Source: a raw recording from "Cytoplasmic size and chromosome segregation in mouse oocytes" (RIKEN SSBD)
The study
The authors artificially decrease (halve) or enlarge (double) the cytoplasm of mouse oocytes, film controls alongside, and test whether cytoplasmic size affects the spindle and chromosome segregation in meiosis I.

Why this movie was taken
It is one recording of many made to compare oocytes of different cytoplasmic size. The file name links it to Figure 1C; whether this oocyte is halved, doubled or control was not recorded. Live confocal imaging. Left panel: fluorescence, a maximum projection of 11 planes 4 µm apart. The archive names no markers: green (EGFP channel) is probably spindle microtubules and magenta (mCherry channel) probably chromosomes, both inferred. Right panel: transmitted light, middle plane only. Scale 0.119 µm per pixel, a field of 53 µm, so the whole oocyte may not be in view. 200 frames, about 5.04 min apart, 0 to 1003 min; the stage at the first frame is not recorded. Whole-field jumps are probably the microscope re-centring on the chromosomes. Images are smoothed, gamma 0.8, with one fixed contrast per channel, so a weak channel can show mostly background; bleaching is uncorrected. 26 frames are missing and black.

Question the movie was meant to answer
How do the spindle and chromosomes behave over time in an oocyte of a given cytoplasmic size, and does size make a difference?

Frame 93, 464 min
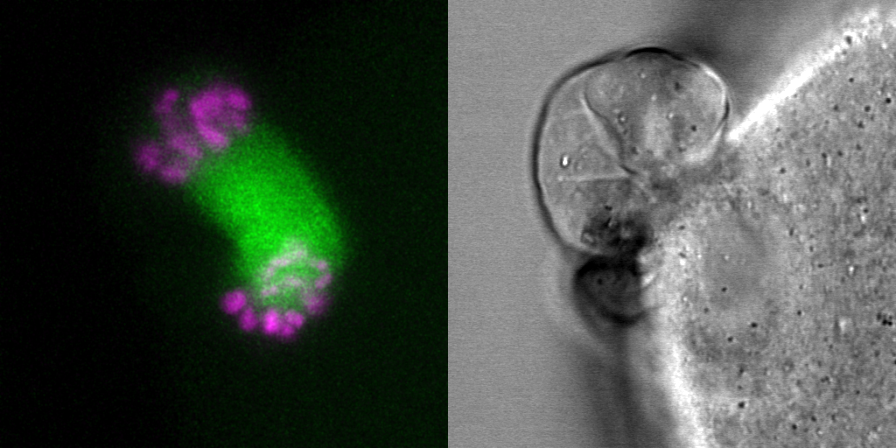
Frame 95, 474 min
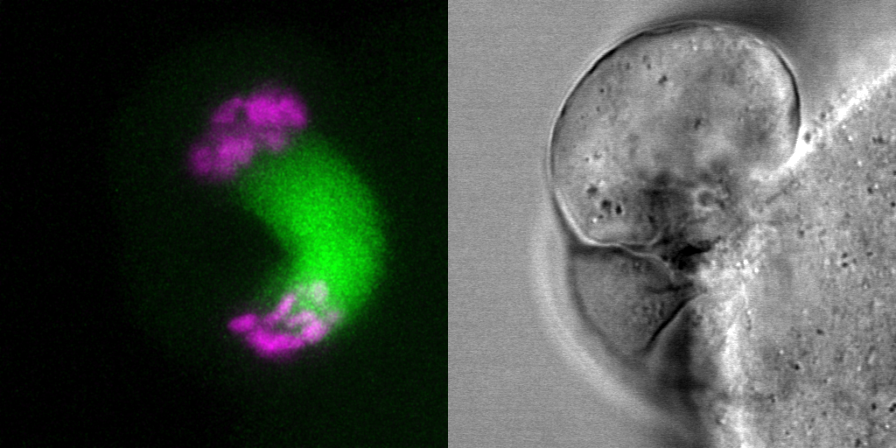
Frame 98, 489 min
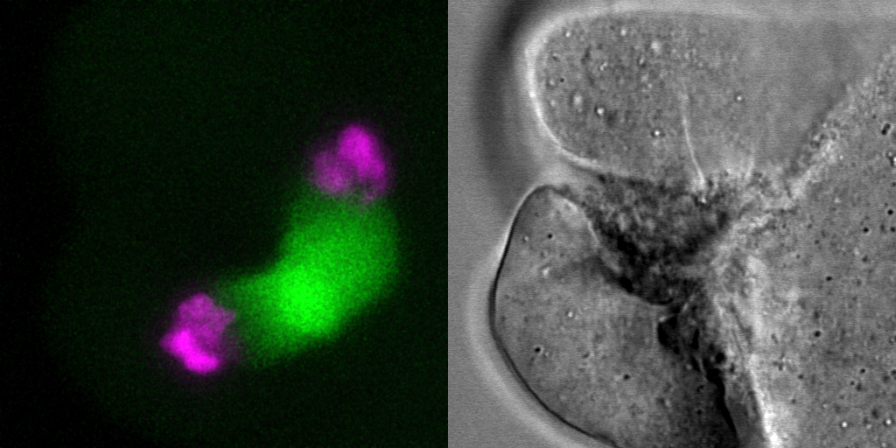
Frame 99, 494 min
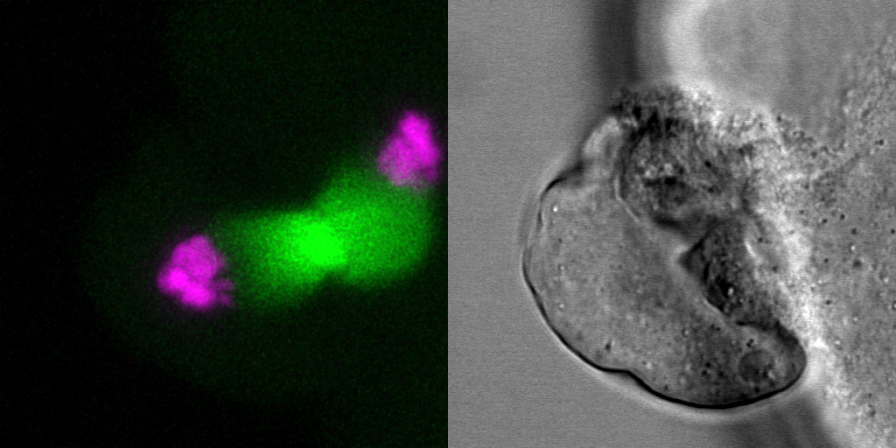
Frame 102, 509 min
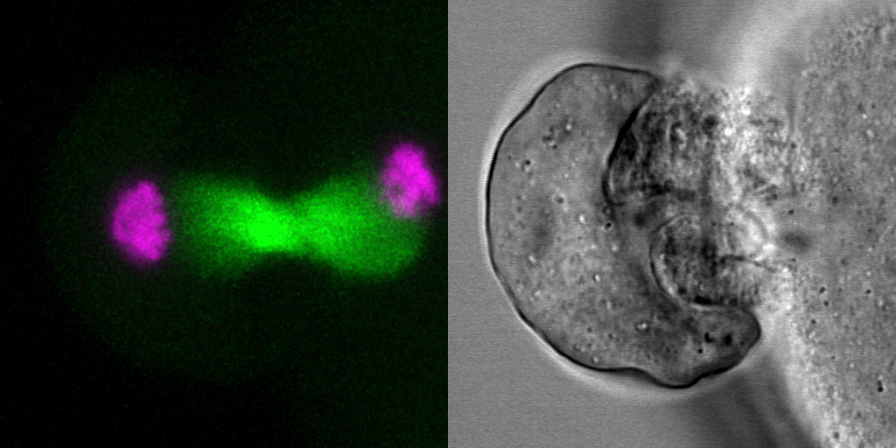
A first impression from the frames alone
In meiosis I the oocyte raises two protrusions, keeps the chromosome set that lay in the first and discards the set in the second. The cortex bulges over one homologue set at 449 min and the lobe fills with granular cytoplasm. A second lobe then grows over the other set (474-489 min). In the step to 494 min the spindle turns by about 20 degrees, its midzone pinches and the first lobe sinks back, so the second becomes the polar body. Mouse meiosis II is reported to resolve two protrusions this way (PMC8448345), but the background does not predict it for meiosis I. The fate of each homologue set was therefore still reversible about 45 min after anaphase onset. A spindle lying along the surface probably lets each set signal to its own patch of cortex. A large cell might make this more likely, which is a guess.

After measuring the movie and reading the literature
First bulge sinks, second becomes polar body
In this mouse oocyte's first division one chromosome set moved into a first surface bulge, a second bulge then rose by the other set, and within about 50 minutes the spindle swung round so that the second bulge became the polar body and the first set ended up back in the egg; one of three other oocytes probably did the same.

What could not be tested comes first: there is no z-stack, membrane, actin or RhoA marker, cell size class is unrecorded, and the source paper's full text was not available. Mechanism and cell-size effects therefore stay open, and 'inside a lobe' means inside in projection.

A mouse oocyte usually pushes one end of its first meiotic spindle outward, and the chromosomes there leave in the polar body. This oocyte took a detour. Its spindle lay beside and nearly along the surface when anaphase began at about 446 min. A lobe rose by the upper homologue set at 449 min. By 459-464 min 72-92% of that set's signal lay beyond the lobe's base, and none of the other set's. A second lobe rose from 464-469 min on the other side. The spindle bent and turned by about 115 degrees in projection. From 494 to 524 min, in every frame, the upper set was wholly in the egg and the lower set wholly in the protrusion, which became the polar body. The first lobe had merged with the egg outline by 499 min. The sets cannot have been confused: their axis turned by at most 23 degrees per frame.

The first reader's sequence is thus right. Rotation and midzone narrowing were gradual, not one step to 494 min. By eye only, the set seems to leave the first lobe before the lobe sinks.

Across the four oocytes watched, two lobes appear in three (L28 less clearly). A set moved outward and then kept appears in two: here, and in L28 from two early frames and one late one. L13 also has two lobes, one of which flattens, but its spindle turns along z and the winner cannot be named. L49 speaks against a general rule: one lobe, and the outer set stays out in all seven usable frames. The spindle in L49 had tilted outward by one frame into anaphase, so angle may matter, but four uncontrolled cells do not test that.

The nearest known result is PMC8448345, where the mouse meiosis II spindle rotates between two protrusions and the one over the retained set collapses. PMC6168559 describes non-perpendicular spindles in meiosis I that still divide asymmetrically, without two lobes in the text read; its Fig. 8f could not be viewed. What is left as new is the sequence in meiosis I in which the set first moved outward is the one kept. Projection could create apparent entry of the set into the lobe (about 20%), and could hide a lobe lying behind the egg, but could not create the swap of sets between inside and outside by mislabelling. I judge it a new case of a known kind.

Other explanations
1. Set A lay above or below lobe 1, not in it (about 20%): cannot be excluded without z, because both the chromosomes and the silhouette are projections; the overlap over frames 92-95 and spindle fluorescence reaching into the lobe in frames 91-94 speak against it. Two lobes would remain; exchange would fall. 2. One folded protrusion, or lobe 1 passing out of the transmitted-light plane (about 10%): folds are visible; against, the EGFP silhouette projected over 11 planes 4 um apart shows two lobes with a cleft, then one. A lobe moving behind the egg along z would be hidden in that projection. 3. Whole-cell rolling produces the apparent rotation or lobe loss (about 5-10%): the egg edge stays on the same side, but lobe 1 reaches the field edge at frames 97-98, so its merger is only partly in view. 4. Zona removal or micromanipulation favours it: untestable, treatment not recorded.

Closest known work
Nearest: PMC8448345 (opened), mouse meiosis II: two protrusions above the two DNA clusters, spindle rotation, one cluster extruded, the protrusion over the internalised cluster collapses, choice called stochastic. Same: morphology and order. Differs: meiosis II; lobes described together rather than in sequence. PMC6168559 (opened), mouse meiosis I: most spindles perpendicular, but non-perpendicular cortical spindles occur; if one pole anchors, protrusion and asymmetric division follow (n=13, Fig. 8f, Movie 33, which I could not view and which might show something similar). It notes that others reported a parallel spindle rotating 90 degrees in meiosis I, and protrusions that recede when the spindle collapses. Differs: no two lobes or exchange of sets in the passages read. PMC3690527 (opened): two Cdc42-GTP protrusions in anaphase II, one cap in anaphase I. PMC3179692 (opened): cap protrusion and one-sided furrow rotate the meiosis II spindle. PMC7341875 (keyword search, no match). Left as new: sequential two-lobe competition in meiosis I in which the set first displaced outward is the one kept.

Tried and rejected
Against or unusable: L49 shows no double lobe. L13: the first bulge (frame 101) rises by the upper set, later both sets count as outside (A 0.73 and 1.00, B 1.00 at frames 103-104), a small bleb complicates the picture, one set is hidden along z at 109-112, and the set in the final polar body cannot be identified. The notch chord failed at main 96 (wrong notches) and 97-98 (field edge), at L28 93 and 95 (chords 9.8 and 6.2 um, too short) and in most later L28 frames, at L49 96 and 98, and at most L13 frames. In main frames 90-91 only 0.17-0.29 of set A was beyond the base. My first draft called L28 exchange merely probable and said that set A leaves BEFORE lobe 1 collapses; the second is by eye only (frames 96-98) and is now marked so. Cell size could not be assigned. Bleaching, black frames and label swaps do not explain it.

